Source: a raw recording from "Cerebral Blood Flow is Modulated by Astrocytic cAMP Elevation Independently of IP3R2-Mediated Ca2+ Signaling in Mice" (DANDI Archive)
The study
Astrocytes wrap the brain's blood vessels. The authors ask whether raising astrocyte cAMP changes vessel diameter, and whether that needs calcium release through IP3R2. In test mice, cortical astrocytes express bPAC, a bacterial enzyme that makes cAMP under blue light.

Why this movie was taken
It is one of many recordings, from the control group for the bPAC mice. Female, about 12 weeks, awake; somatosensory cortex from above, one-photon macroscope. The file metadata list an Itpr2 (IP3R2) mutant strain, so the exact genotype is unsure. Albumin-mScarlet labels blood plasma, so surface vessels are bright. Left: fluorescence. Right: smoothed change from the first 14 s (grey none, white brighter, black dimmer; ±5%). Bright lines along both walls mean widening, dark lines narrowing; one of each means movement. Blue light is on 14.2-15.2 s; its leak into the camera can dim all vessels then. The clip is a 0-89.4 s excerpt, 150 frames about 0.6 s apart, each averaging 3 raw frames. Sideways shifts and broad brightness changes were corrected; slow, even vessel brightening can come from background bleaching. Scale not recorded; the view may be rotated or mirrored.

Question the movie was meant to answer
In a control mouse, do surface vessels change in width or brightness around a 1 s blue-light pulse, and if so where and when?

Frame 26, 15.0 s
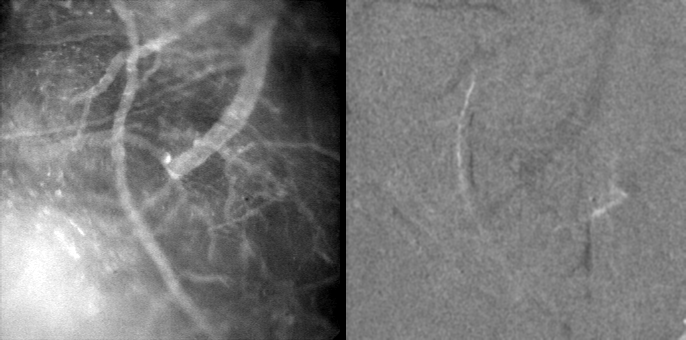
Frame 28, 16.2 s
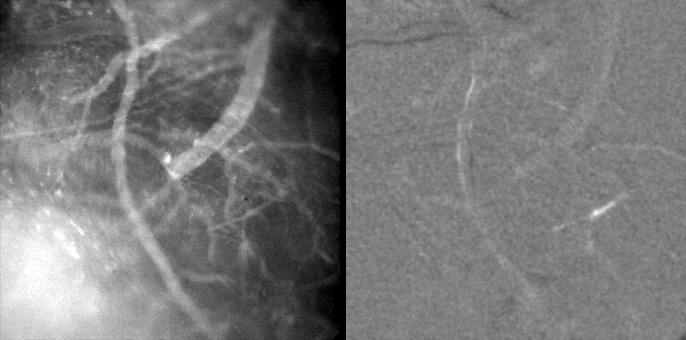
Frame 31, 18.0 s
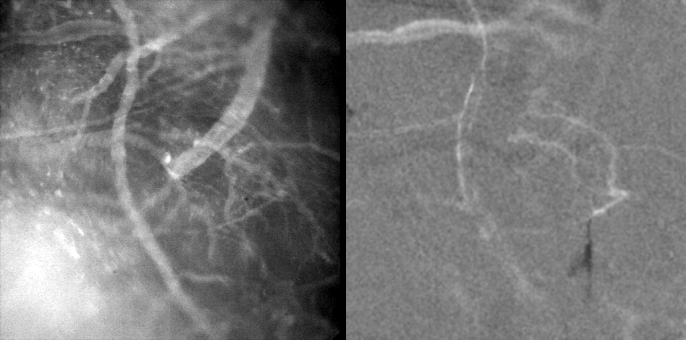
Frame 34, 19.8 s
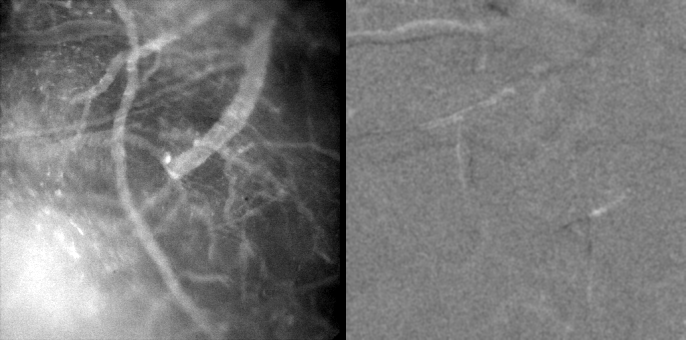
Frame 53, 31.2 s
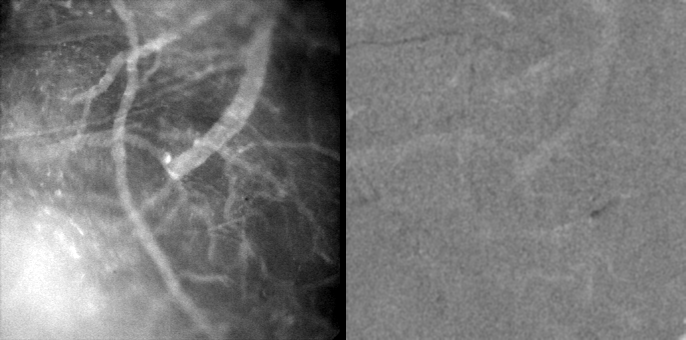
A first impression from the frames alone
The artery's two bends repeatedly bulge outward together, with or without dilation, as if the vessel lengthens or buckles. Seen: in the middle bend the wall facing away from the trunk is bright, often with a dark line on the trunk-facing wall (15.0, 47.4, 73.8, 81.6-86.4 s). Near the upper end the bright wall is the other one (47.4, 73.8, 81.6-84.0 s). Each bend therefore moves toward its own convex side, which makes the artery more sinuous; at 55.8 s the middle seems to move slightly back. The bend change starts during the light before clear widening, and lasts to about 86 s, after the large dilation has ended by about 83 s. A rigid image shift cannot move two parts of one vessel in opposite directions. Established: arteries under higher pressure can lengthen and become more tortuous. Inference: the notes' 'sideways shift' may be one repeated mechanical mode, driven by a pressure or arousal surge, partly separate from muscle tone. Local tissue deformation remains the main alternative.

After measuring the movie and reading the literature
One brain artery bows sideways, sometimes without widening
In an awake control mouse, one curved artery on the brain surface bowed sideways by under a pixel around a light flash and again about a minute later; its two bends moved in opposite directions in three of six widening episodes after the flash, and the last bowing outlived the widening by a few seconds.

The claim rests on one artery in one mouse. After the light, its two bends were displaced in opposite directions in 19 of 126 frames, against 0 of 23 before, and in 3 of 6 widening episodes; one of those three is a single frame. No pressure, movement or depth measurement exists, and the two-bend pattern was not convincingly repeated elsewhere.

Within those limits the movement is real. I traced the artery and fitted sideways shift, width and brightness together. Planted dilation or brightening gave at most 0.10 px of false shift, and a planted 0.5 px shift was recovered. The middle bend moved toward its convex side by 0.83 px at 15.0 s and up to 0.91 px at 81.6 s, with a baseline sd of 0.11. At 83.4 s both walls of the middle bend moved left and both walls of the upper bend right, which neither a rigid shift nor simple dilation explains. The result survives different background corrections.

The movement is partly separate from diameter. At 15.0 s the artery was only 0.15 px wider; at 85.2 s width was at baseline, with the middle bend still 0.40 px out. Yet shift and width correlate (0.56), and asymmetric dilation probably contributes when width is large.

Several parts of the first report fail. At the light only the middle bend moved. At 73.8 s the clean upper bend did not pass 2 sd. There was no backward movement at 55.8 s. The start during the light cannot be separated from light leak. A slow 0.2 px offset between episodes inflates some counts.

Mechanism is inference. Bowing by slight lengthening would fit, with about 0.2-0.25% extra path. An affine warp would need strains of 1-4%, far above the background. The vein did not bow, but a crossing vessel also shifted, so local deformation, or layers sliding at different depths, remains a serious rival. Arousal is plausible because control mice in the same preparation dilate to blue light, attributed to startle.

One of five other movies shows a bend bowing, up to 0.85 px; its second bend moved oppositely in only 7 of 126 frames, without correlation overall. The others offer no clean arterial negative.

The nearest paper opened describes lateral retinal vessel pulsation. What is left is a slower version in a pial artery. The source paper could not be read. Averaging and alignment may blur or offset the motion but are unlikely to create opposite movement of two bends. The practical message is modest: a fixed line across a bent artery may mix sideways motion into its diameter.

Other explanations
1) Local non-rigid deformation, or vessels at different depths sliding under skull and dura, with refraction through wet thinned skull: not excluded, 0.28. For: a crossing vessel also moves; marker depth unknown; a tissue-wide rightward motion of about 0.2-0.3 px at 15 s. Against: flanking patches and vein do not follow the artery.
2) Asymmetric dilation with one wall held: contributes at 18 and 79.8 s; middle shift correlates with width (0.56). Against: 83-85 s, when both walls of each bend move the same way and width is near baseline. 0.15.
3) Affine warp or magnification: fits 84% of the artery pattern but needs strains of about 1-4%, against about 0.03% in the background. 0.04.
4) Rigid shift or registration: cannot give opposite directions; can shift all values by a common amount. 0.03.
5) Brightness of vessel or crossing vessel: planted tests at most 0.08-0.10 px; matters for the top bend and for the weakest upper-bend values. 0.03.
6) Slow drift: explains the 24-72 s offset and some of the middle-only frames, not the transients. 0.02.

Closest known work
Nearest opened: PMC13387277 (passages read), lateral pulsation of retinal vessels. Same: sub-pixel sideways wall motion, asymmetric between walls, with largest motion noted where wall curvature is strong. Differs: retina, cardiac cycle, one wall more than the other. Left as new: slow bowing of a brain-surface artery over seconds, with two bends in opposite directions, in one artery.
PMC10487464 (passages read): same awake thinned-skull method; control mice dilate to blue light, attributed to seeing it and startle. Differs: diameter only.
PMC7979157 (passages read): pial periarterial flow; the returned passages do not address lateral artery motion.
Search openings only, not opened: PMC7441569, PMC9107702 (dilation deforming brain tissue and perivascular space, models); PMC8414815 (artery buckling theory).

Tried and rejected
Rejected as main causes: rigid shift; affine warp; fit leakage from dilation or brightness; anomalous or repeated frames (none seen in frame differences); saturation (0.23% of pixels, artery mean at most 192 of 255); choice of background smoothing.
Measurements against the reading: 3 of 6 post-light widenings and the pre-light one lack the opposite-bend pattern; upper bend still at light onset; slow offset; raw middle-upper correlation only moderate (0.35 inverted, 0.20 at baseline); width-shift correlation 0.56; motion of a crossing vessel; no two-bend coupling in rec_16130380. Corrected from my first draft: 'no comparable motion elsewhere' was too strong, because several traces were off-centre and one vessel in rec_16130387 moved.
Processing: each frame averages 3 raw frames (0.6 s), which blurs faster motion and cannot resolve order within a frame; alignment can add a common shift; division by broad brightness and smoothing cannot easily make both walls of two bends move oppositely. The excerpt ends before full recovery, and the right panel is scaled to the first 14 s, so drift appears as displacement. Raw frames were not available to check.

